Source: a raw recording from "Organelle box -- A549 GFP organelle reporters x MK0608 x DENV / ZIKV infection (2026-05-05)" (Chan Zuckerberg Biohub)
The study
Live A549 human lung adenocarcinoma cells carrying one GFP organelle marker and one mCherry virus reporter were imaged with or without dengue (DENV) or Zika infection, in MK-0608, an inhibitor of viral genome replication, or its solvent DMSO.

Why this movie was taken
It is one field of 16 from well D3, uninfected with 30 µM MK-0608, a drug control without virus; well D2 is uninfected with DMSO. Top left: GFP-G3BP1, a stress granule marker. Top right: label-free phase, one plane. Bottom left: mCherry pAL40, a DENV infection sensor; from general knowledge, such sensors are anchored in the endoplasmic reticulum and move into the nucleus once cut by the viral protease. Bottom right: merge, GFP green, mCherry magenta. Spinning-disk confocal, 0.353 µm per pixel; four frames at 0, 6, 12 and 18 h after the first. Drug timing is not stated. GFP is a maximum projection that may not span the whole cell depth; fluorescence is reduced in size, gamma 0.7, and can saturate. Bleaching, drift and focus are uncorrected. Cells may move, divide or detach unseen between frames; fields of one well may overlap.

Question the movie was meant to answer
Without virus but with the drug, how do G3BP1 and sensor distribution, and the cells themselves, look over 18 h?

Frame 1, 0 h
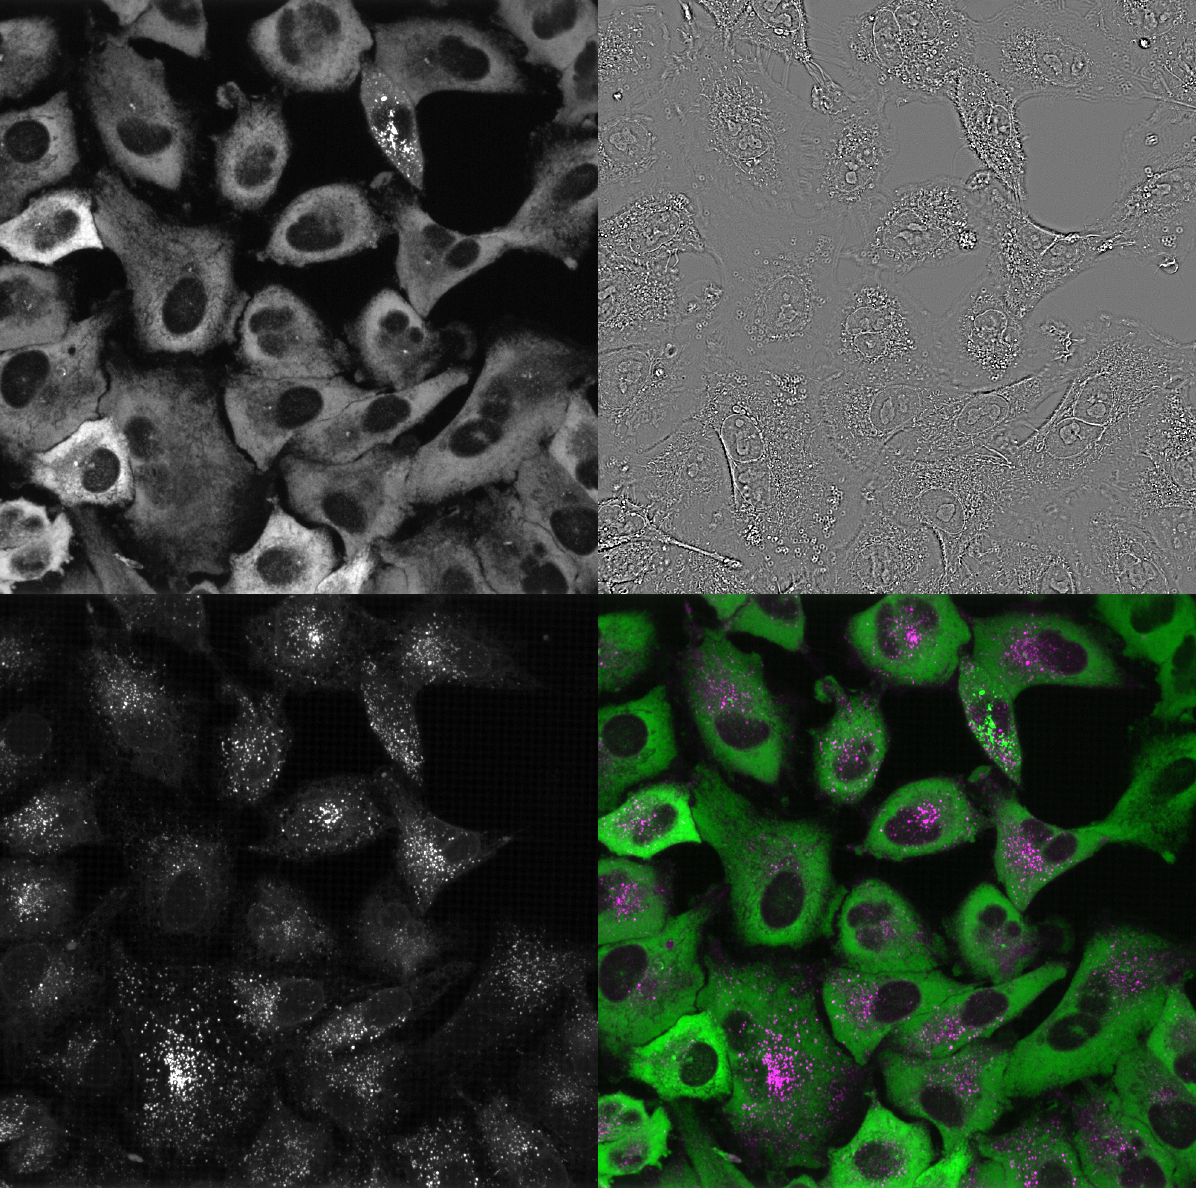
These A549 cells are at rest with respect to stress granules. G3BP1 is an RNA-binding protein that normally stays dissolved in the cytoplasm; when translation stalls, mRNA released from ribosomes condenses with it (PMC10824102). Here it fills the cytoplasm evenly and is largely kept out of the nuclei in nearly every cell, with brightness differing between neighbours, probably from unequal reporter expression. One narrow cell bordering the open gap is the exception, packed with bright, irregular G3BP1 clumps, the largest about 16 µm². They could be stress granules or aggregated reporter in an ailing cell, and one time point cannot separate these. A few other cells hold only isolated specks.

The DENV sensor should not build up in nuclei without viral protease, and it does not, but nuclei are not empty of signal either. Their faint level, often with a rim consistent with ER and nuclear envelope, is typically about 0.9 of the nearby cytoplasm between puncta, against 0.2 for G3BP1; out-of-focus ER could supply much of it. The brightest signal is in puncta clustered beside nuclei, possibly lysosomes, where mCherry fluorescence persists (PMC3931630). Several G3BP1-positive cells near the right edge carry almost no sensor and could not report protease.

The cells are mostly spread and attached, in an incomplete layer, and several have lobed or multiple nuclei, including one very large cell with two nuclei and widely scattered puncta. MK-0608 is a nucleoside analogue aimed at the viral polymerase, so the field tests whether the drug alone provokes granules, sensor relocation or cell loss; attributing any change to it needs well D2.

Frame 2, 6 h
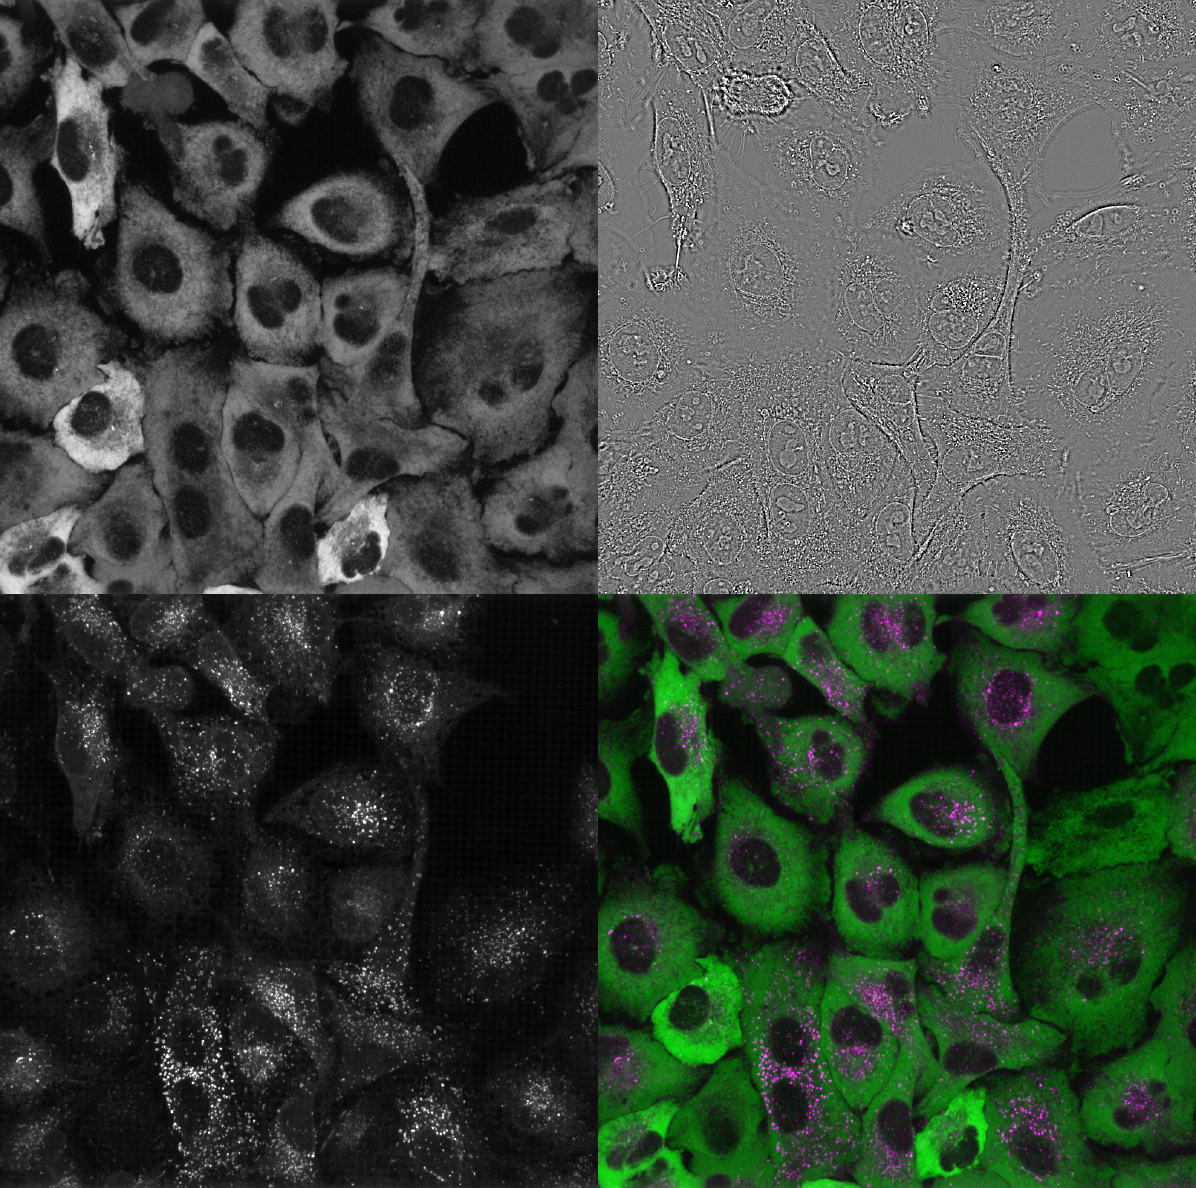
Over these six hours the cells mainly crawled and re-spread, and the stress granule system stayed off. The open gap has narrowed, with G3BP1-labelled cells now covering about 86% of the field against 74% before, neighbours have changed places, and a long, thin cytoplasmic strand now runs between two cell bodies beside it, probably a tail stretched by a migrating cell. G3BP1 remains diffuse in almost every cell, arguing against a widespread, lasting translation block, although granules that formed and dissolved between frames would be missed.

The clump-filled cell can no longer be identified: it may have dissolved its clumps, moved away or detached. Its loss leaves no sign that the clumps spread to other cells.

The sensor still does not concentrate in nuclei, as expected without viral protease; most hold a faint signal no stronger than the cytoplasm beside them. Its puncta stay mostly perinuclear, and in the large binucleate cell, still in place from 0 h, they surround two nuclei; spots over nuclei may lie above or below them. One cell has rounded up, with dim, smooth G3BP1, no nuclear shadow and a two-lobed outline; it may be dividing or losing attachment. Most others remain well spread, so gross drug toxicity is not evident.

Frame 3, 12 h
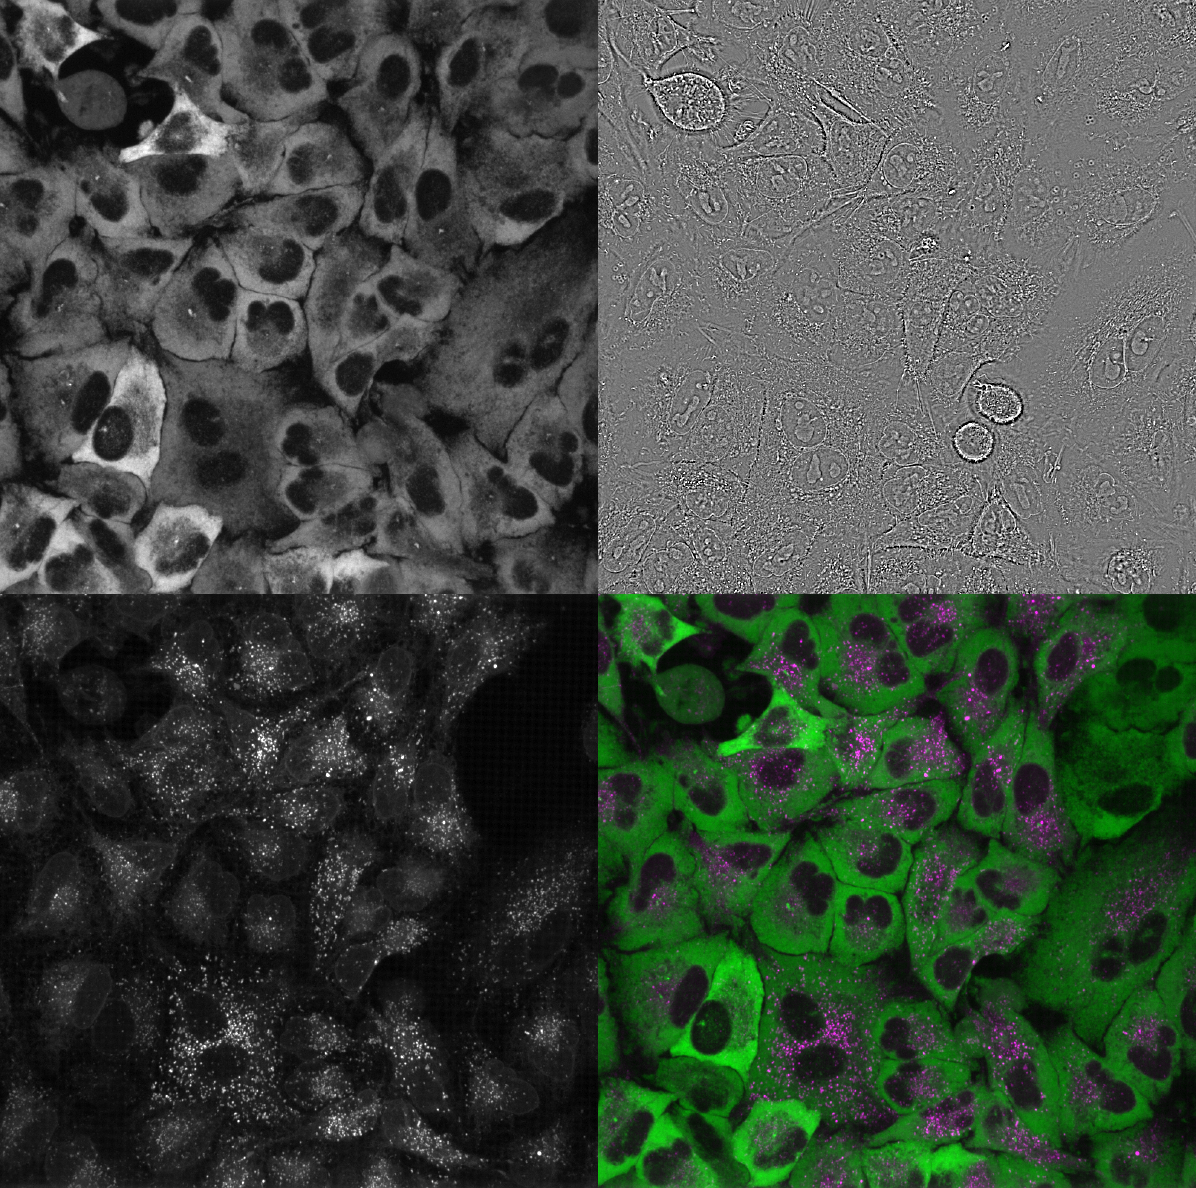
The cells have closed most of the remaining open space and now form a nearly continuous layer over about 93% of the field, meeting along narrow borders. More nuclei share the field than at 6 h, so division, inward migration or both added cells. The long strand is gone, probably retracted as its cell moved or broken.

Stress granules remain off: G3BP1 is still diffuse and mostly outside nuclei, with only scattered specks, and brightly expressing cells show no widespread clumping. The sensor does not accumulate in nuclei. In the large binucleate cell, its puncta crowd around and between the nuclei but extend far into the spread cytoplasm. Cells at the right edge contain G3BP1 but almost no sensor, as at 0 and 6 h, so they could not report protease.

One large cell, about 23 µm across, has rounded up and is probably in mitosis: G3BP1 fills it without a nuclear shadow except for a dark central bar roughly 10 µm long, as expected of aligned chromosomes excluding the protein, and the sensor puncta are pushed aside from its centre. Two smaller round neighbours, about 14 µm across, also contain smooth G3BP1 with no nuclear shadow; they could be a newly divided pair or loosening cells. Crowding and spreading continue under the drug, arguing against widespread toxicity.

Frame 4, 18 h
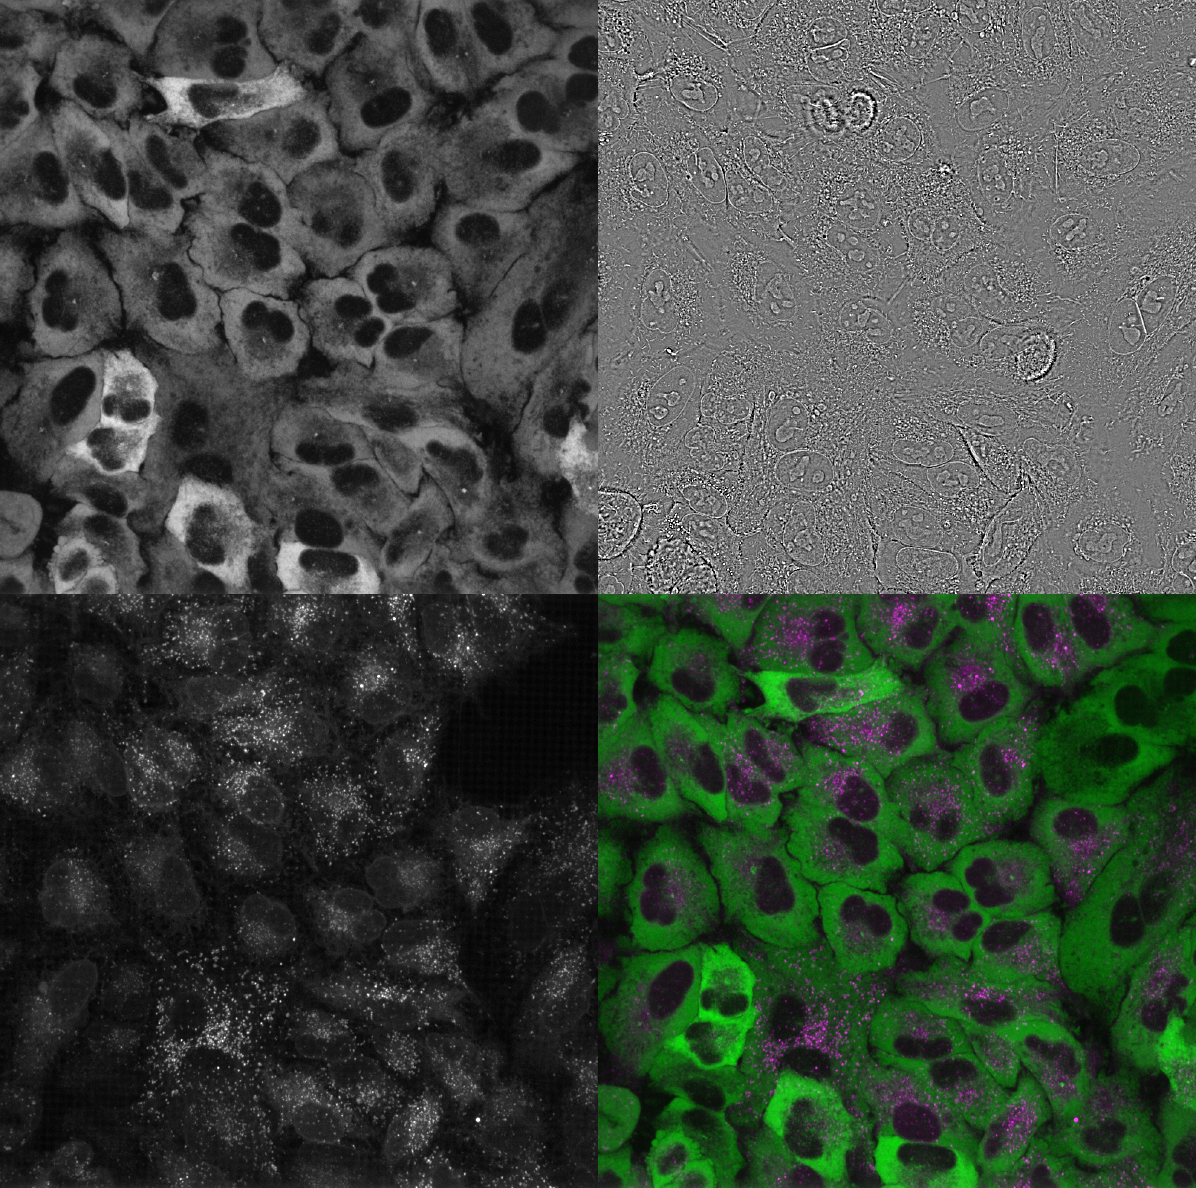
The cells keep packing together, and at least one has very probably divided. Where a single strongly G3BP1-expressing cell with one oval nucleus lay beside the large binucleate cell, two equally bright cells with lobed or paired nuclei now share its place, separated by a border. Together they cover a little more area than the single cell did but hold almost the same total G3BP1 fluorescence, within about 2%, as when a mother splits her reporter between daughters; a bright neighbour moving in should have added to it.

The gap that held the large, probably mitotic cell has closed; that cell either divided, spread or left unseen. Another rounded cell, cut by the left edge, now has G3BP1 throughout, no nuclear shadow and a dark curved central bar, so it too is probably in mitosis. The two small round bodies have moved or gone. Others appear elsewhere, and these, unlike the earlier pair, have no clear round G3BP1 counterparts, so loose cells or debris above the layer seem likelier than mitosis, although the projection may miss them.

G3BP1 stays diffuse apart from specks and one uneven, cut-off cell at the right edge. The sensor still does not concentrate in nuclei. Across the four time points, the drug without virus shows neither widespread lasting granules nor sensor relocation, and division evidently continues in its presence.

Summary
G3BP1 stays dissolved in the cytoplasm until stalled translation releases mRNA for it to condense with. The virus sensor should not build up in the nucleus unless viral protease cuts it; a related ER-anchored reporter works this way (PMC9640912). Both systems stayed largely at rest while the cells migrated, divided and filled the field, covering about 74, 86, 93 and 95% of it in turn. At 0 h, G3BP1 was diffuse except in one clump-filled cell and scattered specks elsewhere, and the sensor formed mainly perinuclear puncta, possibly lysosomal. By 6 h the clump-filled cell could no longer be identified, neighbours had rearranged and a long cytoplasmic strand had appeared. By 12 h the strand was gone, a denser, nearly continuous layer had formed, and one large rounded cell was probably in mitosis. By 18 h two bright cells had replaced one while sharing the same total G3BP1 signal, so division is very likely, and another rounded cell at the left edge was probably mitotic. Six-hour gaps leave the fate of most cells inferred.

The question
The movie answers the descriptive question fairly clearly. G3BP1 remains diffuse and mostly cytoplasmic in nearly all cells in all four frames; the clump-filled cell at 0 h and an uneven, cut-off cell at 18 h are isolated exceptions. The sensor never concentrates in nuclei, though their faint signal is close to that of the nearby cytoplasm (typical ratio 0.8 to 0.9), so it is not strictly excluded. Two vehicle fields from D2 look alike: diffuse G3BP1 with similar specks, a nuclear sensor ratio of about 0.8 to 1.0, filling of open space and rising numbers of nuclei. This argues against a large effect of the drug on these readouts. Brief granules, slower division and small losses could still be missed. A few fields from one well each, unknown drug timing and no infected or stressed control mean that subtle effects stay open and that the movie does not show the readouts can respond.

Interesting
Many cells have lobed or multiple nuclei, including the probable daughters at 18 h, and a large binucleate cell appears to persist from 0 to 18 h. Failed cytokinesis, fusion or abnormal chromosome segregation could explain this. Vehicle fields contain lobed nuclei too, already at 0 h, so the drug is not needed for them. I am confident of the shapes, not the cause; DNA and lamin labels, minute-scale imaging and counts across both wells would test it.

Several G3BP1-positive cells near the right edge carry almost no sensor at all four times, and sensor-poor cells also occur under vehicle. They could be clones that lost or silenced it. The low signal is clear; clonality is a guess. Sorting, reporter sequencing and lineage tracking would test it.

Sensor puncta spread widely through the large binucleate cell but cluster tightly in many neighbours. Cell size or microtubule organisation might set this spread. I am fairly sure of the contrast but unsure of the mechanism; LAMP1 and tubulin labelling, then nocodazole, would test it.

